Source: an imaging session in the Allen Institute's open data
# When a grating stays on, inhibition in a running mouse's visual cortex changes hands

A pattern of stripes sits motionless in front of a running mouse. For about seven seconds the inhibitory neurons of her primary visual cortex hold a steady balance. Then, although nothing has happened on the screen, the cells that prefer stripes fade, and a larger, shallower group that prefers a blank screen takes over. By fifteen seconds the inhibitory network has moved about a third of the way towards its blank-screen state. A new pattern reverses most of this within two seconds.

This slow handover is the most striking feature of one hour of recording from one mouse. It showed itself because she abandoned her task partway through and ran, and because this early stage of training leaves pictures on the screen for a long time.

## The circuit and the experiment

Cortical inhibitory neurons come in several families. Parvalbumin cells restrain the cell bodies of excitatory neurons, and somatostatin cells restrain their dendrites. VIP cells mainly inhibit other inhibitory cells, and layer 1 is dominated by the Lamp5 family, which includes neurogliaform cells. Somatostatin and VIP cells inhibit each other and have opposite tastes: somatostatin cells respond to high contrast, whereas many VIP cells are suppressed by it (Millman et al., 2020, eLife). Which family is active therefore matters as much as how much inhibition there is.

In this six-month-old female, inhibitory neurons of all families carried the calcium indicator jGCaMP8s. The recording followed 811 cell bodies in eight planes, 46 to 268 µm deep, across a 400 µm square of layers 1 and 2/3, about eleven times a second. Nothing in it identifies a cell's family. Activity is given as percent brightening above a cell's baseline, and differences in percentage points.

The mouse was at the first rewarded-for-licking stage of a change-detection task, which uses static, full-screen gratings (Garrett et al., 2020, eLife). The grating switched between vertical and horizontal 287 times. A prompt lick earned water, except on 21 changes when water came free. Premature licks postpone the change, so gratings lasted from 5 to 52 seconds, with a median of 9.6. Each orientation came in two versions, half a turn apart. Twenty seconds without a grating, taken here to be a blank screen, opened and closed the session.

The hour had two parts. For 25 minutes the mouse mostly sat and worked, catching 81 of 104 changes (78%), where her habit of frequent licking would alone have caught about 38%. Then, after 0.84 ml of water, she began to run at a median of 30 cm/s and caught 2 of 162. I call these the working and running periods.

## Two opposed groups lie at different depths

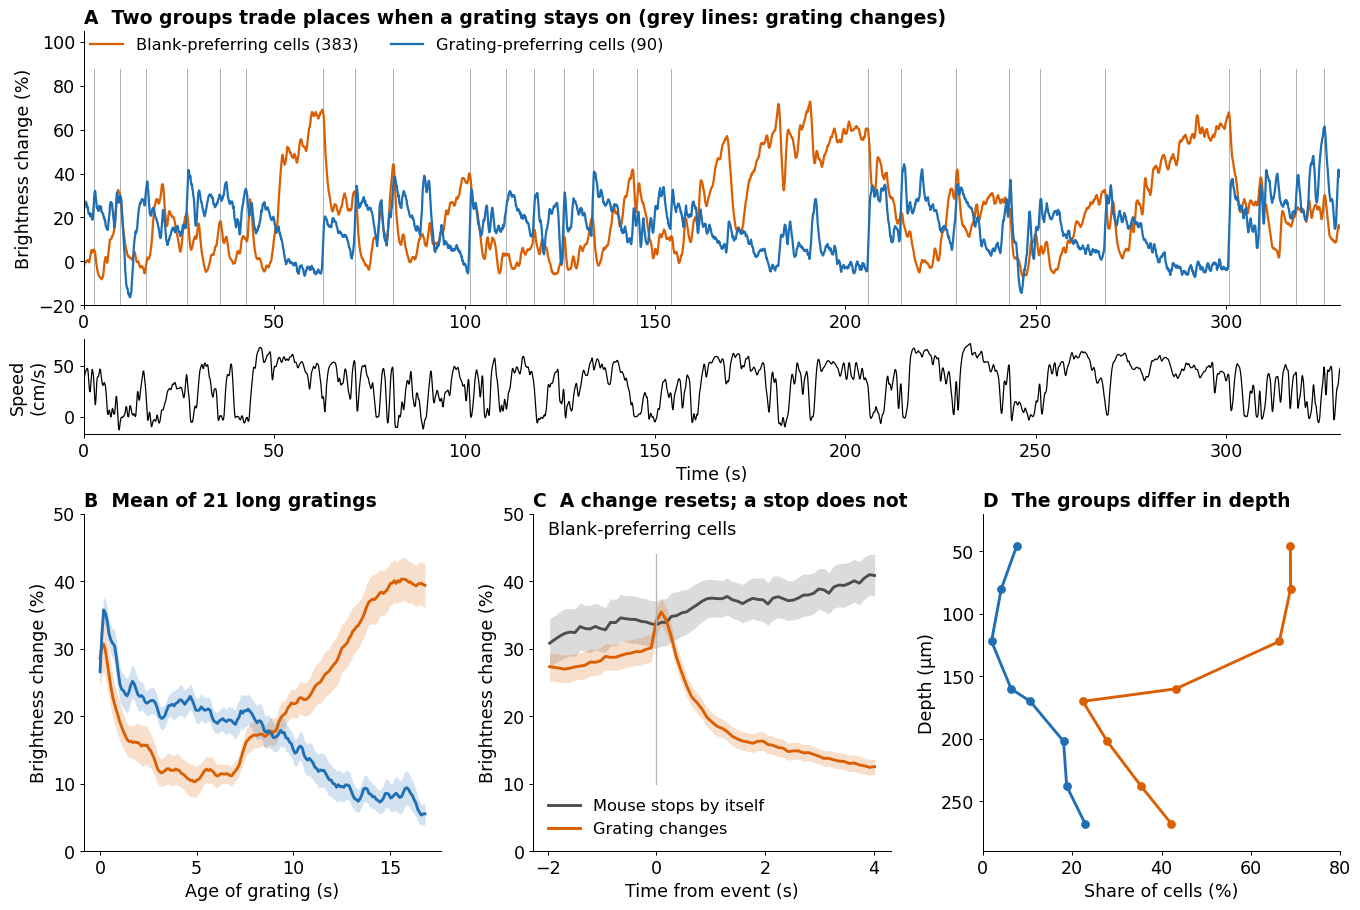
When the last grating vanished, cells moved in opposite directions. In 383 cells (47%), activity rose above its level during fresh gratings by more than the cell's usual fluctuation. In 90 cells (11%) it fell by as much. I call these two ends of a continuum blank-preferring and grating-preferring cells. The split rests on one short episode, but about four in five cells of each group leaned the same way during the opening blank, an hour earlier.

Blank-preferring cells made up 68% of the cells at 46–122 µm and 34% of those at 202–268 µm. Grating-preferring cells ran the other way, from 4% to 20% (panel D). Near the surface, then, the typical inhibitory neuron was held down by a full-screen pattern.

The blank-preferring group probably contains VIP and Lamp5 cells, some of which gratings suppress, along with cells of the Sncg family, which gratings almost always suppress (Bugeon et al., 2022, Nature). The grating-preferring group behaves like somatostatin or parvalbumin cells. Both assignments are inferences from depth and response.

## An ageing grating passes activity from one group to the other

Twenty-one gratings of the running period, none used to define the groups, lasted more than 17 seconds. Between a fresh grating (2–5 seconds old) and an old one (14–17 seconds), blank-preferring cells tripled their signal, from 13% to 39%. Grating-preferring cells fell from 22% to 8%. The rise appeared in 19 of the 21 gratings and the fall in 18. The average rise began at about seven seconds, and the two groups crossed near nine (panel B; shading is the standard error). Single episodes could be much more abrupt (panel A). The exchange was unequal: cells in neither group also rose, from 12% to 20%, and the mean signal of all cells doubled.

Individually, 271 blank-preferring cells rose reliably and none fell, while 56 grating-preferring cells fell and four rose. Across all cells, the effect of an old grating correlated with the effect of the blank screen at 0.56, a value almost never reached at randomly shifted times.

The next grating undid the handover. After 85 changes that ended a grating at least eight seconds old, blank-preferring cells dropped from 29% to 14%, and grating-preferring cells recovered from 14% to 24%.

Running is the obvious rival explanation, because it excites many interneurons and because the mouse braked at most changes. But her mean speed was 37 cm/s for both fresh and old gratings. When she stopped of her own accord during an ageing grating, 34 times, the blank-preferring cells stayed up, going from 34% to 39% (panel C). When the grating changed and she did not brake, 14 times, they reset anyway. Grating age predicted 46% of the variance in this group's activity on held-out gratings. Running, licking and time in the session predicted 30%, and everything together 61%. Movement contributes, but the picture's age contributes more.

Most long gratings included touches of the spout, yet 19 without any showed the handover under way by 9–11 seconds. Stray light from surrounding fibres rose equally around both groups, so it cannot produce the split. It does make the size of the fall uncertain: 14 points with that light subtracted, as is standard, and only 2 without.

One possible mechanism is adaptation acting on a seesaw. As visual drive to the grating-preferring cells wanes, they would release their rivals, which would then suppress them further. Mutual inhibition would explain the delay and the abrupt episodes. Other work has found that VIP and parvalbumin cells grow more active over ten seconds of a drifting grating while most somatostatin cells decline (Heintz et al., 2022, Nature Communications). This session adds that the cells which grow are mostly those that prefer no pattern at all. It does not show that the two groups are connected.

## The handover is partial, and late and one-sided while the mouse works

It is tempting to say that the grating fades from sight, as a steadily fixated pattern does for people. The data argue against so strong a reading. Blank-preferring cells reached 50% after twenty seconds, still well short of their 87% on the closing blank. More tellingly, the population still identified which of the four gratings was present in all 24 long gratings of the running period, at 14–17 seconds, by the same activity patterns that identified fresh ones. The balance between groups tracked how old the picture was, while finer differences between cells kept track of what it was.

The working period was different. By 14–17 seconds, over 25 long gratings, blank-preferring cells had risen from 7% to 19%, but cells in neither group had risen just as much. The resemblance to the blank screen was only 0.10. Blank-preferring cells pulled ahead later. In 19 gratings that lasted longer still, they climbed from 9% to 32% beyond twenty seconds, against 21% for cells in neither group, and the resemblance reached about 0.4. The next grating brought them back to 18%. Grating-preferring cells, however, stayed at 14%.

Blank-preferring cells can therefore rise without running, and without their rivals fading. The seesaw cannot be the whole mechanism, and these cells may also be released by adapting inputs that were not recorded.

One guess for the delay is that the working mouse kept refreshing the image. She fidgeted and licked about every five seconds, sooner than the handover begins, and each unprompted bout lifted grating-preferring cells from 4% to 25%. Head-fixed mice move their eyes when they try to move their heads (Meyer et al., 2020, Current Biology). Against this, stops during running did not reset the circuit. Alternatively, the arousal of running may hasten the rise. Eye and pupil measurements were not available to decide.

## Cells distinguish gratings of the same orientation

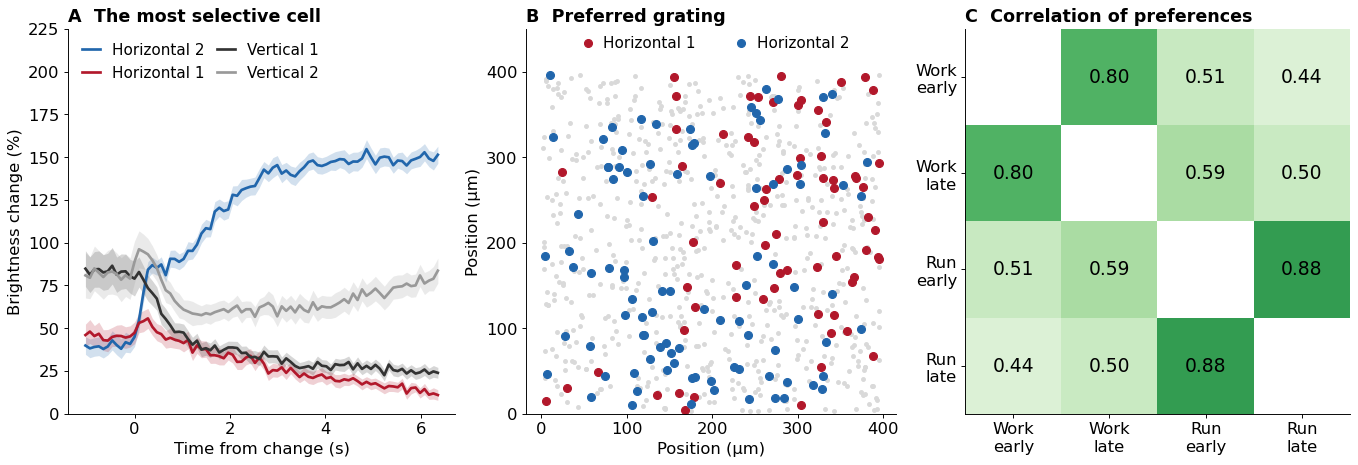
The two horizontal gratings mean the same thing in the task. Half a turn leaves orientation unchanged and presumably just moves the light and dark bars. Yet during running, 54% of cells reliably distinguished them, compared with 46% that distinguished horizontal from vertical. The average cell's signal differed by 12 points between the two horizontal gratings, and by 9 to 10 between a horizontal and a vertical one. The most selective cell, at 170 µm, held 143% for one horizontal grating and 24% for the other (panel A).

The population told the horizontal pair apart on all 143 held-out presentations, with the mouse sitting or running, so speed is not the explanation. The difference began at once, then reached half its size after about 1.3 seconds and levelled off near five, a build-up that the slow calcium signal exaggerates. Strongly selective cells, whose two responses differed by more than their trial-to-trial scatter, formed 11% of cells above 130 µm and 27% below.

The preference formed a rough map (panel B). In the third of the field at one end, 20% of strongly selective cells favoured the first horizontal grating. In the opposite third, about 250 µm away, 70% did. The surrounding mesh of inhibitory fibres showed a smooth gradient too. The cells were not simply borrowing its light, because their own differences were nearly four times larger and 22% of them opposed their surroundings. Orientation preference had no such gradient.

Neighbouring points in visual cortex view neighbouring points on the screen, so the map is probably the imprint of a broad stripe, or its edge, on the cortex. Pooling input from nearby cells would blur orientation while preserving this sort of local signal.

The vertical pair was distinguished less well: by 20% of cells during running, and by the population on 90% of presentations during running and 64% during work. Head-fixed mice move their eyes mainly sideways (Meyer et al., 2020). That would shift vertical bars across the retina and leave horizontal bars in place, which could explain the asymmetry. So could an accident of where the bars fell.

## Preferences hold within a state and shift between states

Cells' preferences between the horizontal gratings correlated at 0.80 between the two halves of the working period, and at 0.88 between the halves of the running period. Across the switch in behaviour, adjacent stretches correlated at only 0.59 (panel C above). Orientation preferences did the same, with 0.80 and 0.91 within periods and 0.49 across the switch. This looks like a step rather than steady drift.

Outright reversals were uncommon. Among cells selective in both periods, 112 of 117 kept their preferred orientation and 186 of 211 kept their preferred horizontal grating. Mostly, cells gained or lost selectivity: 165 were orientation selective during work and 372 during running, or about 300 with equal numbers of trials. Running may change which inputs dominate each cell. But the switch happened only once, and a shift of gaze or the loss of drinking-related activity could also explain it.

## The mouse stops answering but keeps noticing

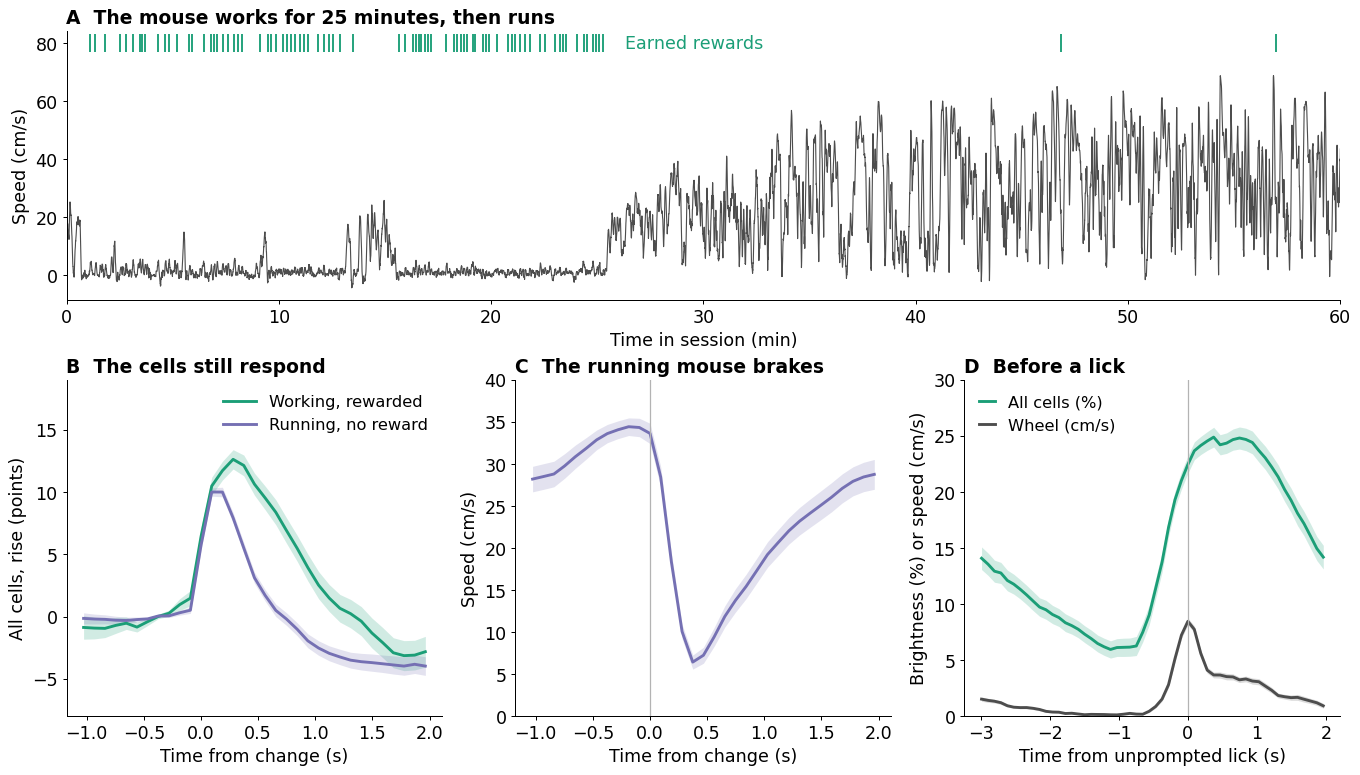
Every kind of change set off a brief burst of inhibitory activity. In the first 0.3 seconds, 77% of cells reliably brightened on rewarded changes in the working period, and 74% did on unrewarded changes in the running period. The average rise was 11.1 points and 9.3 points respectively (panel B), and largely the same cells responded, with a correlation of 0.76. Grating-preferring cells gave three to four times the burst of blank-preferring cells. Catching changes fell from 78% to 1%, while this early response lost only a sixth of its size. It did end about twice as quickly during running, when no drinking followed.

The mouse's legs show that she still saw the changes. On 107 of 127 unrewarded changes that found her running (84%), she cut her speed by more than half within about half a second, typically from 34 to 5 cm/s (panel C). At random moments this happened 11% of the time. She braked about as often after gratings older than 14 seconds (24 of 30) as after younger ones (83 of 97), so the handover did not noticeably blunt her detection of these large changes.

The burst is probably sensory, inherited from the thalamus and from local excitatory cells. What failed after 25 minutes was the link from seeing to licking. She may have been less thirsty, though she still licked after 14 of the 15 free drops in the running period. The braking could be a remnant of the trained response or an innate pause. A score based on licks alone would have missed it.

## Before a lick, inhibition rises with the body

In the working period, lick bouts came a median of 5.2 seconds apart, and the whole population swelled and sank with them. Before 152 unprompted bouts, made from rest and far from any change, mean activity sank to 6% about a second ahead. It then began to climb, roughly 0.6 seconds before the tongue reached the spout, and peaked near 25% (panel D). In all, 84% of cells rose before contact. This swing was larger than the response to a real change.

It is probably not a decision signal. The wheel began to twitch at nearly the same moment, within the timing uncertainty of about a tenth of a second. On 29 occasions the wheel twitched and no lick followed, and the population still rose by 12 points, against 17 when a lick did follow. The preceding dip fits decay from the previous bout. A general movement or arousal input is the simplest account.

Activity was also higher before missed changes than before caught ones, 28% against 12%. But the mouse was usually already moving before a miss, and only five misses came from rest, so this too may reflect her state.

## A few layer 1 cells take things to extremes

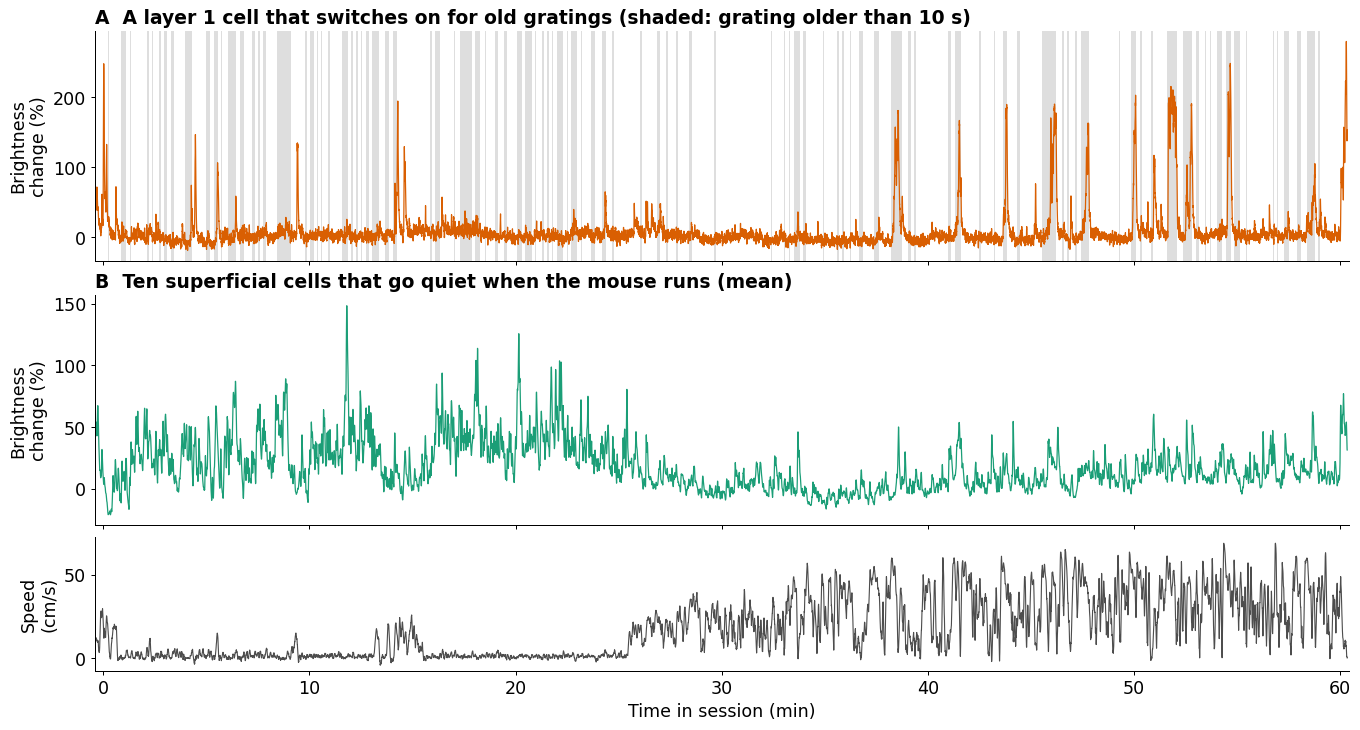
Two cells at 46 µm behaved almost like switches. They rested near baseline for minutes, then jumped to peaks above 200%. In the running period they exceeded 100% for only 4% and 2% of the time. Of that time, 92% and 85% fell during gratings older than ten seconds, which occupied just a quarter of the period. Panel A shows the first of them. Both also came on during the closing blank. More than 50 other cells also peaked mainly during old gratings, though most were less quiet in between. The two may simply be the highest-threshold members of the blank-preferring group.

Ten other cells were much more active while the mouse sat than while she ran, averaging 35% against 9% (panel B). All lay at 46 or 80 µm, depths that held only 27% of the sample. Fading of the indicator cannot explain them. During a short run around minute 15, all ten dropped, to a mean of 8%, while the other cells rose from 14% to 32%. The group then recovered when she sat down. A small shift of focus during running cannot be fully excluded.

These cells did not simply prefer stillness. They rose with lick bouts, stayed low during pauses in the running period, and exceeded 50% while she ran on the closing blank. Sustained running and a grating together seem to hold them down. Sncg cells, whose grating responses fall with running, are candidates, as are the VIP and neurogliaform types that are most active at rest (Bugeon et al., 2022).

## What this session suggests

In this mouse, upper-layer inhibition carried signals on several time scales: a fraction of a second for a change, a few seconds for body movement, and ten to twenty seconds or more for the age of the picture. If the blank-preferring cells are largely VIP cells, their slow rise would release excitatory neurons from dendritic inhibition just as a stale image loses its drive, restoring sensitivity for whatever comes next. Neurogliaform cells among them would instead add dendritic inhibition. Either function is a guess, since no excitatory cells were recorded. The seesaw makes a clear prediction: once these cells are identified molecularly, those that climb during an old grating should be mostly VIP and related types, and those that fade should be mostly somatostatin cells.

